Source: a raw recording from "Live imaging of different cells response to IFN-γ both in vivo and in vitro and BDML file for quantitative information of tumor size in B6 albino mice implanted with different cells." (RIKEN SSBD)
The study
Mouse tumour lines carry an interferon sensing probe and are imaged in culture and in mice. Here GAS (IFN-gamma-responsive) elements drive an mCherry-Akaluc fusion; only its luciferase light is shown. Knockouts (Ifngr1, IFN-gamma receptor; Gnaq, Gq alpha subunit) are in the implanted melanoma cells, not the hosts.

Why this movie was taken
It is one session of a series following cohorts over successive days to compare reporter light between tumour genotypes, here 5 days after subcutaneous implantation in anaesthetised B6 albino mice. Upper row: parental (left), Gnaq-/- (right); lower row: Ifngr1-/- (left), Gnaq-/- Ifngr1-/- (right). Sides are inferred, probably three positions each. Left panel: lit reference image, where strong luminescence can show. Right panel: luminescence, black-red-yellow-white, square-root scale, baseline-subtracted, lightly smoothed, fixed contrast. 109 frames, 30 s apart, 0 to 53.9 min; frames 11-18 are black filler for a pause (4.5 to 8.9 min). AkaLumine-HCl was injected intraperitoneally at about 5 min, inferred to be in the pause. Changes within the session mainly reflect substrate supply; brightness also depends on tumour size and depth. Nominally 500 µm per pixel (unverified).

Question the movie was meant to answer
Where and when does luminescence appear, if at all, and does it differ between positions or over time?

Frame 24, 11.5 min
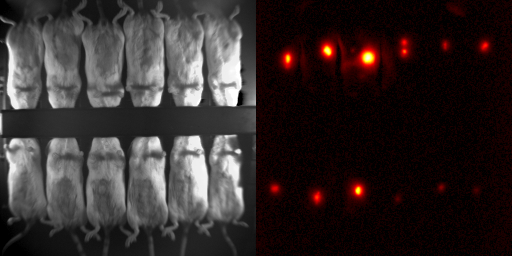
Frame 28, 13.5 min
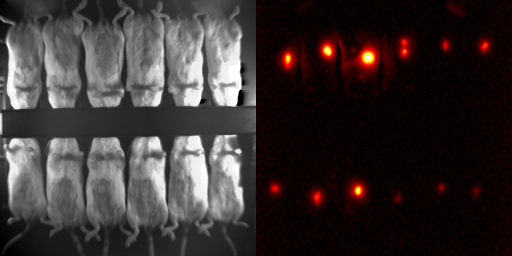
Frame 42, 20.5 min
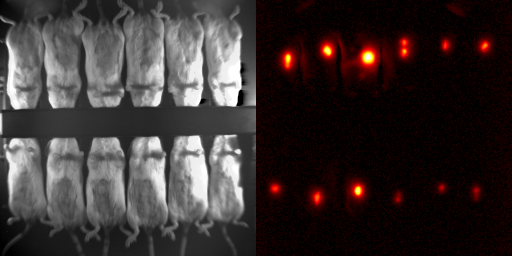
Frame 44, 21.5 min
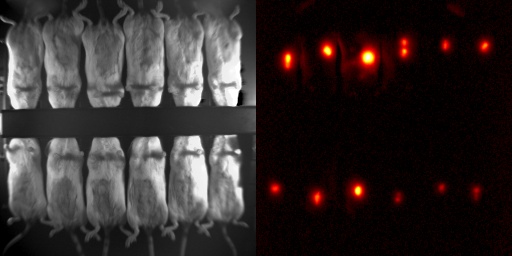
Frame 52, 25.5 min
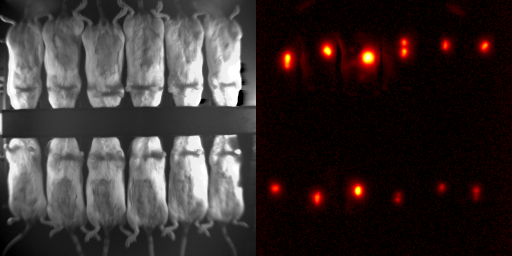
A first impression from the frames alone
Two parts of one tumour light and fade on different schedules. Seen in the frames: the tumour starts as one dominant focus with a weak headward extension, and becomes a two-lobed bar. The earlier measurement was that the headward lobe rose nearly threefold between 11.5 and 25.5 min and then barely faded, while the main lobe gained about a third and later halved. One animal received one intraperitoneal dose, so differences in dose, injection time and whole-body clearance cannot explain this. Inference: local perfusion or diffusion sets much of the light curve, for example a well-vascularised lobe that fills and empties early beside a poorly perfused one that fills slowly and retains AkaLumine. Two separate nodules, or different oxygen supply, would also fit. If so, light at one chosen time misstates reporter content even within a single tumour.

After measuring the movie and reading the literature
Two parts of one tumour light up separately
In one mouse melanoma given a single dose of light-producing substrate, one end brightened and faded early while the other filled more slowly and stayed bright; the same end lagged on days 3, 4 and 5 but hardly on day 7, which suggests, without proving, that the parts are supplied at different speeds.

A luciferase reporter shines only where its substrate arrives, so the shape of a light curve carries information about supply. In one tumour, the outermost parental melanoma, two parts follow different curves. The caudal part peaks near 19.5 min and ends at half its maximum; the headward part peaks near 26 min and ends at 0.85. In plain regions the headward-to-main ratio climbs from 0.18 at 11.5 min to 0.53 at the end. The first reader's numbers hold, except that 'barely faded' is a loss of 14-22%.

Obvious artefacts fail. At two times with equal main-lobe brightness (11.5 and 35.4 min) the headward lobe is 2.6 times brighter at the later one, and the mirror area on the other side stays flat; no fixed display scale, smoothing or spread of light allows this. The body moved less than 0.1 pixel during the main rise, with lobes 6.6 pixels apart.

The lag is present on 3 of 4 May days (3, 4, 5) and unclear on day 7. On the three days the headward curve resembles the main curve delayed with a time constant of 10-11 min; on day 5 the reverse model fails. In other tumours the evidence is smaller: the early-to-late shift keeps its direction over days 3-5 in 5 of 5 May tumours with shifts of at least 0.2 pixel, but 7 of 12 overall. July does not agree with May at the same positions.

Several results go against a wider claim. Only 3 of 5 persistent tumours keep the direction on day 7, and from day 5 to 7 the shift grows in 5 of 9 tumours, so fading with maturing vessels is not supported as a rule. Some tumours have no clear lag.

What is seen is timing; the cause is untested, because there is no perfusion, oxygen or tissue image. Regional supply is the best inference. Two adjacent nodules fit equally well. The animals appear supine (methods of the probable source), so direct diffusion of injected substrate through the abdominal wall remains open. A steady difference in reporter content, depth or oxygen would scale a curve, not delay it.

The probable source, PMC10511040, uses each mouse's session maximum; no regional curve was found in the passages read. The nearest paper opened, PMC2910476, showed whole-tumour peak time shortening over days and blamed immature vessels; PMC4047070 made parametric maps of luciferin flux. What remains new is the repeated difference between two parts of one tumour. It changes maps at a chosen time; the whole-tumour maximum on day 5 loses only about 3.5%.

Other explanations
1. Two adjacent nodules, each with its own supply (about 50%; compatible with the main explanation). For: timing changes in a step over about 4 px with plateaus either side. Blur prevents a decision.
2. Direct entry of intraperitoneal substrate through the abdominal wall or needle track near the caudal part (about 20%; a form of regional supply). For: animals look supine with shaved abdomens; methods of the probable source say supine. Against: same order on three days with separate injections; the early side differs among tumours (headward-early in tumour 8). Not excluded.
3. Oxygen or ATP changing during anaesthesia (about 15% as the main cause). For: hypoxia strongly cuts luciferase light (PMC3723249). Against: a steady deficit scales a curve and does not delay it. Untested here.
4. Reporter content differing between lobes (under 5% as cause of timing): amount alone gives proportional curves, and that fit is poor.
5. Spill-over, display scale, saturation or body rotation (under 3%): contradicted by matched-brightness, mirror-side and registration tests.
6. Fixed depth or skin absorption: scales a curve, does not delay it (inference).

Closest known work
PMC2910476 (opened by keyword), nearest: subcutaneous tumours imaged repeatedly after D-luciferin; peak time shortens over days after inoculation, attributed to developing vessels, and fixed-time readings mislead. Same: slow filling in young tumours. Different: D-luciferin given subcutaneously, one ROI over each whole tumour, no parts. Left as new: different schedules for two parts of one tumour, repeated over three days.
PMC4047070 (opened by keyword): rat eye retinoblastoma; models luciferin flux and its caption lists pseudo-colour parametric images. Same: map of a supply-related quantity. Different: passages read do not describe lobes on different schedules or persistence by day.
PMC3427339 (opened by keyword): vascular-disrupting drug lowers dynamic bioluminescence, validated with Hoechst and CD31; whole tumour.
PMC3723249 (opened by keyword): tourniquet, vasodilator and hypoxia alter tumour light; no regional timing.
PMC3460997 (opened, no match for regional terms): bioluminescence against Doppler with a vascular-disrupting agent.
PMC7996138 (opened by keyword): spatial reporter activity, not substrate kinetics.
PMC10511040 (opened by keyword): probable source, above.

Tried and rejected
First call failed on an import. Three-component fit failed numerically, not pursued. Spill-over, single-brightness scale and body movement rejected as causes. Camera or position effect: July positions do not agree with May, though several single July positions do by chance. General caudal-first rule rejected. Fading of the within-tumour difference by day 7 as a general rule: rejected by the paired count, and dropped. Lagged-copy fit on day 7 not meaningful: lobes nearly synchronous and noisy. Day 4 shows an unexplained late oscillation in the fitted lobes, strongest in the headward one, so its peak time (52.9 min) is unreliable. July tumour 10 (about 0.01 bright): one part at 0.22-0.33 of maximum and another at 0.03-0.08 near 11.5 min, ending at 0.43-0.70 and 0.81-0.88; weak support. July tumour 3: mild gradient only.
'Light at one chosen time misstates reporter content': reporter content is unknown, so untested. For the session maximum the loss from unequal peak times is small: sum of the two raw lobe maxima is 1.035 times the maximum of their sum on day 5.

